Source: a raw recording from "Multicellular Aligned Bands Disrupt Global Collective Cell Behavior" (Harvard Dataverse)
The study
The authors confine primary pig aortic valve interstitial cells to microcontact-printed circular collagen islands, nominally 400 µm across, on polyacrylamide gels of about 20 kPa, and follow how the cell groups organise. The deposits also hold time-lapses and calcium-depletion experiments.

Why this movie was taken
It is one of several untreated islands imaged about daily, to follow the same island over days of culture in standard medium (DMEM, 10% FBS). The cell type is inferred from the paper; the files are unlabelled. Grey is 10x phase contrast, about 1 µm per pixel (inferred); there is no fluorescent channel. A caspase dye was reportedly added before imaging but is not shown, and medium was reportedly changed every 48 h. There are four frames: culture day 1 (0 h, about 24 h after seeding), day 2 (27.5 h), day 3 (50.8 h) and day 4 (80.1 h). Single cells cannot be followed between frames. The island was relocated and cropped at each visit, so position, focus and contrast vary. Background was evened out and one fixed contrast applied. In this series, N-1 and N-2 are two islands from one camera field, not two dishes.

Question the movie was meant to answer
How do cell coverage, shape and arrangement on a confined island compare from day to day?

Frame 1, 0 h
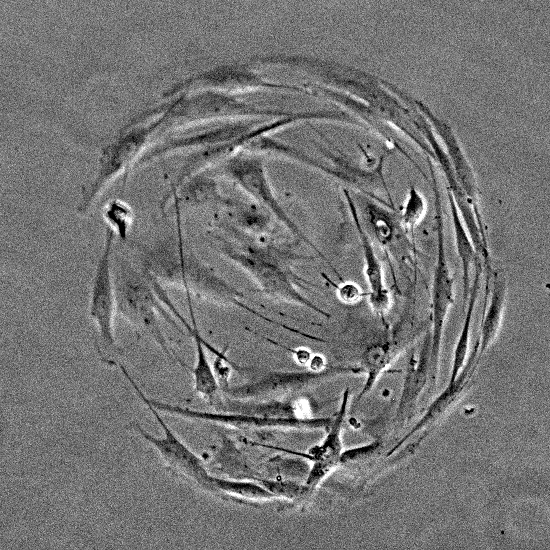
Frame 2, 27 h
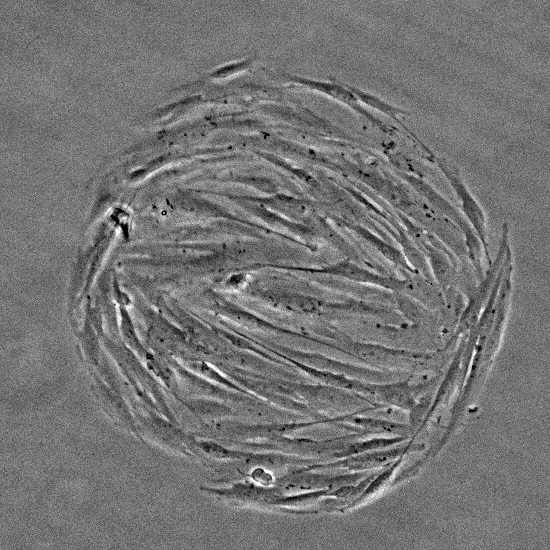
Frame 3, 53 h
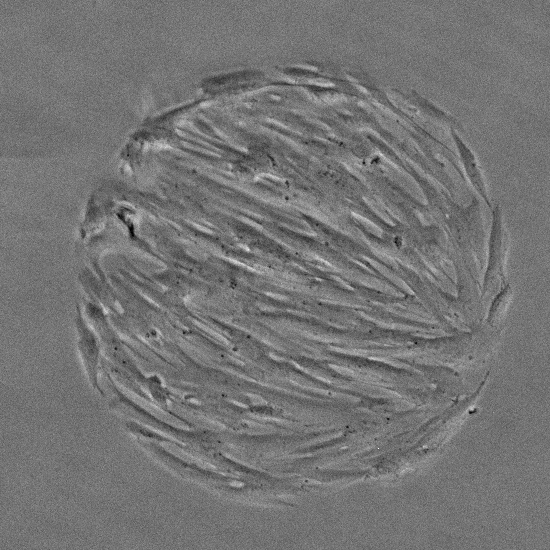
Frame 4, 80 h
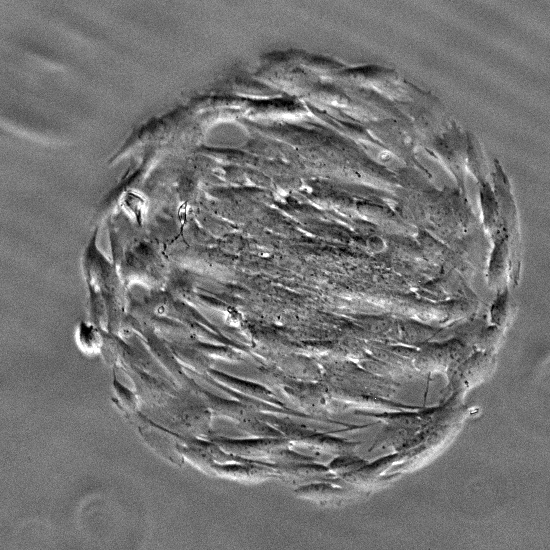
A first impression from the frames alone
Clearings open mainly where the straight interior meets the curved rim, while the island outline stays full size. Seen: at 80 h several smooth-edged clearings lie in the ring between the parallel interior cells and the rim band. The centre shows none of comparable size. A thin straight strand spans the lower-right clearing. The outer footprint is not obviously smaller than at 27 h. Established: spindle-cell layers are pulled mostly along the cell axis and cohere less well where orientations mismatch. Inference: tension may tear the sheet along its internal orientation boundary because the rim stays pinned to the collagen edge. The layer would then fail from inside rather than by retracting at its edge. Local cell death, very thin cells or fluid-filled domes could look the same.

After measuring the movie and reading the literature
Gaps appear in the ring, not the core
On the fourth day, a full-size round patch of pig heart-valve cells shows a few bare-looking gaps in its outer ring and none in its innermost part, but the gaps do not follow changes in cell direction more closely than chance.

Tests that came out against the finding, or could not be run, come first. The openings are no closer to changes in cell direction than random points at the same radius: p=0.68 on this island and p=0.50 on island 7-2. The mean radius of the outlined openings alone is not beyond chance (p=0.11). Height, death, nuclear and force data do not exist here, so whether the openings are cell-free, and what makes them, is untested.

What is seen is narrower. Of 14 smooth patches outlined at 80 h, two have nearly the texture of bare gel, the upper-left oval and the lower-right clearing beside the thin strand, and four more are probable. The left-hand ones cannot be separated from cells and halo. The island is as wide as before (227, 230 and 235 px).

Their absence from the middle is better supported. Taking the smoothest 3% of each frame, 2 of 27 patches lie inside 0.6 of the radius, where 12.0 are expected. Copies of two openings pasted into the core were found 100 of 100 times each, so the detector would have seen them. On day 4 the innermost 0.3 of the radius holds none of 65 patches over three islands (7.6 expected). The wider exclusion holds in two of three; 2-2, out of focus, has 7 of 14 against 6.2. A fixed cutoff did not show it in 7-2 (29 of 53 against 26.7).

This is not purely a fourth-day event. I first read days 2 and 3 as having no central deficit, but that cutoff depended on contrast. The matched search shows 7 against 13.3 on day 3. The right margin was already fairly smooth then, and the oval's site was smooth at 27 h, so some gaps may be old or reopened.

My preferred reading is that the core grows more crowded or layered and stops showing bare gel, while the ring keeps or reopens gaps. Core texture relative to the ring rises from day 1 to day 4 in three of three islands, though modestly, and texture is not thickness. I put this at about 50%. Island 24-1 splits along its cells to the outside by day 3, so failure from inside is not general.

Could processing make this? These are single phase images without projection, and each was cropped, flattened and contrast-fixed. Halo and focus probably account for several weak outlines, but not easily for the two clearest. Four daily frames cannot show how a gap opens.

The source paper could not be opened. The nearest work I opened models spontaneous holes in monolayers; what remains here is where gaps sit in three confined islands. Hourly imaging with nuclear and actin labels and confocal sections would decide it.

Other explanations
1) Tension tears the sheet along the orientation boundary (first reader). For: smooth rounded edges, a strand across one opening, previous-day jump somewhat high (34 vs 25 deg). Against: no excess at matched radius in 2 of 2 islands (p=0.68, 0.50), and one opening lies where mismatch is only 4-9 deg. Needs force or myosin tests, not available. About 12%.
2) Gaps that never fully closed, or thin spread cells. For: right margin fairly smooth at 53 h, oval site smooth at 27 h. Against: most sites not unusually smooth at 53 h, though that frame is low-contrast. About 20%.
3) Local death or detachment. For: debris-like bodies on the island. Against: none seen in the main openings; death dye not shown. About 10%.
4) Focus, phase halo or fluid domes. Halo or cell bodies may account for the 8 unsupported outlines; domes cannot be excluded without height data. About 8%.

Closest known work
Nearest opened: PMC13469578 (passages), a simulation of spontaneous holes in monolayers from strain at topological defects, citing MDCK experiments on soft substrates. Same: holes opening inside a cell sheet. Differs: epithelial setting, moving defects, no confined spindle-cell disc. Left as new here: only the position of gaps relative to the core in three confined valve-cell islands.
PMC8478414 (passages): fibroblasts on circular patterns condense and align radially at the edge; rigid substrate, no gaps in the passages read.
PMC10019763 (passages): spindle-cell sheets form second layers; no openings in the passages read.
PMC7614076 (the cited MDCK experiment): tried, not available.
PMC11525174 (abstract only): rupture of stretched epithelial monolayers.

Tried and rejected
Not runnable here: height, nuclei, death label, actin, force, myosin inhibition, hourly imaging. Two early detectors were too strict at 80 h, and one masking run failed on 2-2. The fixed noise cutoff depends on image contrast; its reading that days 2-3 had no deficit was withdrawn after the contrast-matched test. Its near-zero p treats clustered patches as independent and is not relied on. The orientation boundary was tested in two islands and gave no excess.

